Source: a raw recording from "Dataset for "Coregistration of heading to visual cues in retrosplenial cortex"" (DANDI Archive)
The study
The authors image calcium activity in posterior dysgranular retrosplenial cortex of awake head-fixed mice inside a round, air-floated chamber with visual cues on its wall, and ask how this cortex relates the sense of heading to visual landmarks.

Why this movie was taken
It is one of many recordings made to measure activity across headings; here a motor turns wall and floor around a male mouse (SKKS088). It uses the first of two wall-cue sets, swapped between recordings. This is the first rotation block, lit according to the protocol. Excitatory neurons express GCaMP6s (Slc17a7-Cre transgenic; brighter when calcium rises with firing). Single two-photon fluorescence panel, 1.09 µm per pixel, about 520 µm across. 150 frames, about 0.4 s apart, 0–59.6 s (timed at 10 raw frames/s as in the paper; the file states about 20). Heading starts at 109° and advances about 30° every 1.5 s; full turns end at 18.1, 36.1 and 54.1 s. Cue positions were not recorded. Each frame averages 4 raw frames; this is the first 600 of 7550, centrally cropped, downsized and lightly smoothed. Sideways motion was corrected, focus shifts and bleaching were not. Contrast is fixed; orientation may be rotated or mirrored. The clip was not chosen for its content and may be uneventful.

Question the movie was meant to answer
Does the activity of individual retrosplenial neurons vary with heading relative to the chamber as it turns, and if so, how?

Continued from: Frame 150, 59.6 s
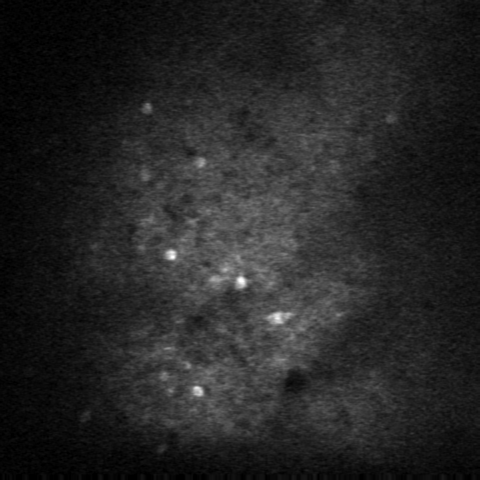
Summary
Excitatory retrosplenial neurons combine visual and head-direction-related input. With the head fixed, heading-locked firing would need cues or other sensory or motor signals. The chamber turned steadily at about 20°/s, so slow GCaMP6s signals smear each burst across tens of degrees.

Activity was sparse and moved between neurons. Few somata stood out at 0.0 s; neuropil and many cells then rose together within about 1.2 s, and by 2–3 s three neurons saturated the display. One of these, the isolated cell, fired again at 8.0, 30.4 and 34.8 s. Another stayed mostly saturated from about 2 to 46 s, nearly reached neuropil level at 49.2 s and saturated again by 50.0 s. Other bursts included one near 12.8 s, a triangular cell peaking at 14.4 s, a cell 60 µm from the persistent one at 13.6, 23.2, 32.4 and 49.2 s, and an 80 µm neighbour at 37.2 and 55.2 s. Somata returned at the same places and the dark vessel and soma pattern changed only slowly, so firing explains most rapid changes better than depth shifts.

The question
The movie answers this only partly, and weakly. Individual neurons' activity clearly varied while the chamber turned, but dependence on heading is not established. The best candidate is the 60 µm cell, rising near 21°, 36° and 14° on the three turns, but also near 214° on the second. A distant soma flared near 200° on turns two and three only, and the 80 µm cell near 117–134° on the last two passes. Against this, the three-cell activation of 2–3 s did not recur, the isolated cell rose near 130°, 265°, 355° and 85°, and the persistent neuron was saturated across most headings. Across about 100 somata, rises were no more likely to repeat one turn later than at other delays, and the number repeating on all three turns was only at the upper edge of chance. Just over three turns, one direction, shared bursts and unknown cue positions prevent a firm conclusion, and tuning of some cells is not excluded.

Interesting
First, the persistent neuron held high calcium for over 40 s, lost it and regained it within 0.8 s. Sustained drive linked to arousal or movement is plausible; unhealthy calcium handling is a rival. That its calcium changed greatly is fairly certain, the cause is not. Pupil and movement tracking, less clipped data and targeted electrical recording would test this.

Second, roughly three to five times more somata were bright at 1.6–3.2 s than after 24 s. A second mouse recorded from the same point in its protocol showed a similar early neuropil rise and later decline, whereas clips starting later did not show the rise. Arousal at onset followed by adaptation could explain this, but a start-up change in illumination, bleaching and slow drift could too; confidence is low. Repeating block onsets, with a calcium-insensitive reference label and volumetric imaging, would separate them.

Third, several neurons and the neuropil rose together near 30.4 s and again near 49–50 s, both close to 0–20°. A cue seen at that heading or a bout of movement could drive both; movement tracking and more turns would tell them apart. Two neurons about 25 µm apart nevertheless diverged by 12.8 s, so shared drive is not the whole story.

